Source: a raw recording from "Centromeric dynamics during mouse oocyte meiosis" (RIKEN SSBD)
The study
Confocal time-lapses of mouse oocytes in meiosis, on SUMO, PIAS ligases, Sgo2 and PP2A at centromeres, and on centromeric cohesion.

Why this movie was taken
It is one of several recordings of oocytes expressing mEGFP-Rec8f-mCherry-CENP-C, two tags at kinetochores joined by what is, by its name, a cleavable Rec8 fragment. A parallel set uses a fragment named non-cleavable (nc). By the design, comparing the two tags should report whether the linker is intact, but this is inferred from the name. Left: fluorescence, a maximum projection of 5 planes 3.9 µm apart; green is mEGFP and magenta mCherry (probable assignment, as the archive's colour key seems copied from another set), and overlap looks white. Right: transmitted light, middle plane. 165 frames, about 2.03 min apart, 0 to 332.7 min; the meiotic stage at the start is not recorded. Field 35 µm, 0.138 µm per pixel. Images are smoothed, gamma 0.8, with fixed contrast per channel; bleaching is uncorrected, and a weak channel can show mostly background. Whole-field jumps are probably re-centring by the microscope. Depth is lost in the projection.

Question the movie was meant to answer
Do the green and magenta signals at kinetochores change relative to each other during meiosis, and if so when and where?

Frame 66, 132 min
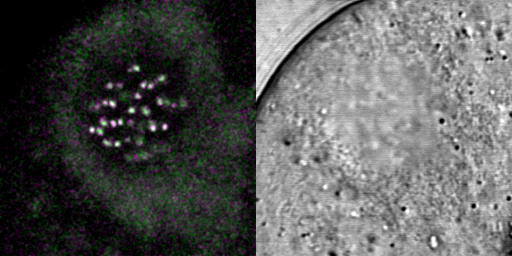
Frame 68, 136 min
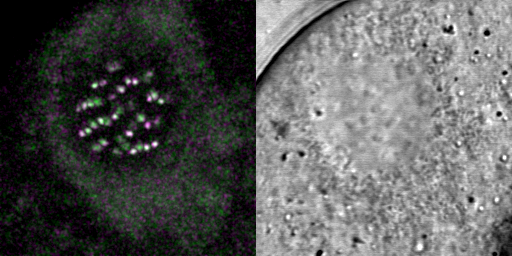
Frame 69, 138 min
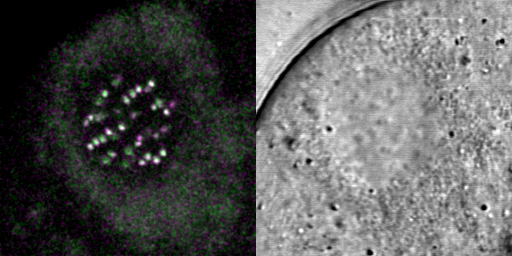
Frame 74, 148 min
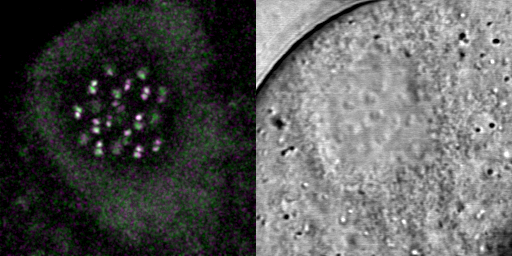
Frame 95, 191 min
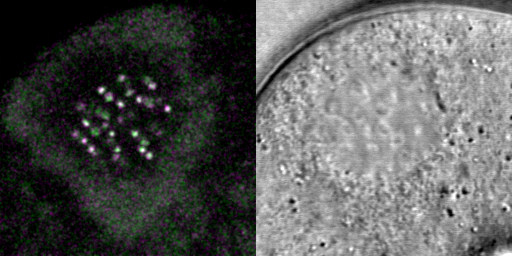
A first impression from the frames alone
Kinetochore pairs turn together by a large angle while the array hardly rotates. The frames show close kinetochore pairs sharing one lean. At 138 min they lie in shallow files. They stand steeply by 142-150 min and lean the opposite way by 181-191 min, and the overall layout does not rotate to match. My notes put the turn at about 80° between 148 and 221 min. Rotation of the cell or spindle within the image plane would carry the layout along too. The simplest inference is a spindle seen almost pole-on whose small tilt changes direction, so that its axis precesses slowly. A rolling oocyte could do the same, as could a steadily changing lateral offset between optical planes. If the cause is biological, the motion suggests a steady torque on the spindle, perhaps from actin or cytoplasmic flow, during the approach to the cortex and afterwards.

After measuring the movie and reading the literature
Egg's spindle probably tilts past line of sight
In a mouse egg filmed almost straight down its chromosome-separating spindle, the paired chromosome spots seem to turn by about 140 degrees while their layout stays nearly still, most likely because the whole array tilts in depth by roughly 40 to 70 degrees, as it also seems to do in one of three sister eggs.

What cannot be tested comes first. The raw planes are not available, so the depth of each kinetochore is inferred, and a rigid tilt is not clearly separable from a sideways offset between planes.

What is seen is solid in this oocyte. From frame 67 to 111 (134-223 min) kinetochore pairs share one direction, which turns from about 20 to 164 degrees, more than the 80 degrees first noted. The alignment beats a random-spot null in 95% of frames 67-110. The layout meanwhile rotates by no more than about 14 degrees, with a method that recovers an artificial 24 degree turn.

The likeliest explanation is geometric. If the spindle is seen nearly pole-on, a modest tilt past the line of sight swings the projected pair direction widely. Pairs are short when the direction turns fastest, although the shortest values sit at the search floor. Tracked spots need a third dimension: planar motion leaves larger held-out errors. The fitted tilt is 40-70 degrees depending on the fit, and may be overestimated, because the fitted pairs are shorter than pairs measured earlier in the movie. A one-way tilt is enough; steady precession is not needed.

The pattern is counted in 2 of 4 Rec8f oocytes. In L4, pairs turn about 75 degrees with a nearly static layout, and the same fit gives a 37 degree tilt. L7 passes through a pole-on view but mainly rotates in the plane, and the rigid model fails there. L8 keeps one direction for two hours but could not be tracked. The two non-cleavable movies opened were not testable.

The projection is essential to the appearance: it turns a depth tilt into an apparent turn. Could the imaging alone produce it? An offset common to all oocytes is unlikely, since siblings differ at the same frames in the few comparisons possible, and the turn does not follow field jumps. Near-horizontal pairs recur in several movies, however, so an offset particular to one oocyte keeps about 10%.

Whether the spindle turned or the oocyte rolled is untested; the cortex bearing drifts about 30 degrees, which fits both. No torque is shown.

The source paper was not found. The nearest paper opened, PMC6959240, already lets the meiosis I spindle rotate in its model. What remains is mainly a caution against reading pair direction or spacing from projections.

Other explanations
(1) Whole-oocyte roll: about 40%. FOR: nearest-cortex bearing drifts about 30 deg, 132-136 (f61-73) to 120 (f93-101) to 104 (f121-125). AGAINST: spindle migration would do the same; arc fits are rough. Not excluded.
(2) Lateral offset between planes: about 10%. FOR: shear fits as well in main and better in L7; near-horizontal pair directions recur (main f1-15 and f107-114, L8 f101-163, L7 f121-131), which a scan-direction offset could favour. AGAINST: turn size unrelated to field jumps (Spearman 0.03, p 0.85) and axis unrelated to jump direction (mean cos2 0.08). Valid same-frame sibling comparisons are few because pairs in siblings are mostly below the null level at f67-96: L4 turns 136 to 77 at f37-46 while main stays near 137-161 at f40-49; L7 is at 66-41 (f140-152) while L8 stays at 174-181. This excludes one offset shared by all oocytes, not an offset particular to one oocyte.
(3) In-plane rotation: excluded as the main cause.
(4) Independent turning of each bivalent inside a fixed spindle: about 3%; not expected to share one direction.
(5) Chance neighbour alignment: rejected by null, though rows at f65-69 mix pairs with neighbouring bivalents.

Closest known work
Nearest opened: PMC6959240 (passages read), mouse oocyte MI spindle migration by formin-2 actin and mitochondria; its 2D model gives the spindle, a rigid ellipse, both translation and rotation. Same: whole-spindle rotation in MI is already allowed for. Differs: modelled in the plane; no kinetochore pairs seen pole-on. PMC6680117 (passages read): 3D centromere tracking relative to the spindle axis in mouse meiosis II; differs in stage and in treating single chromosomes. PMC7253481 (Methods passages read): similar live kinetochore imaging, z every 1.5 um, shown as projections; tilt not among the passages read. PMC8448345 (abstract only, not opened): meiosis II spindle rotation after activation. Left as new: only an example of out-of-plane tilt read from pair direction in a projection, in 2 oocytes; ordinary in kind.

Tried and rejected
Single-frame peaks sometimes pick neighbouring bivalents (f65-66, f106); second-harmonic angle used alongside. First tracker fragmented, replaced. First cortex fit poor, residuals 15-30 px before f113, replaced by arc search, unreliable at f41-51. Coarse-blur registration slipped at f107-111. Rigid versus shear not decisive. L8 registration tied and tracking gave no tracks. L7 rigid fit failed.

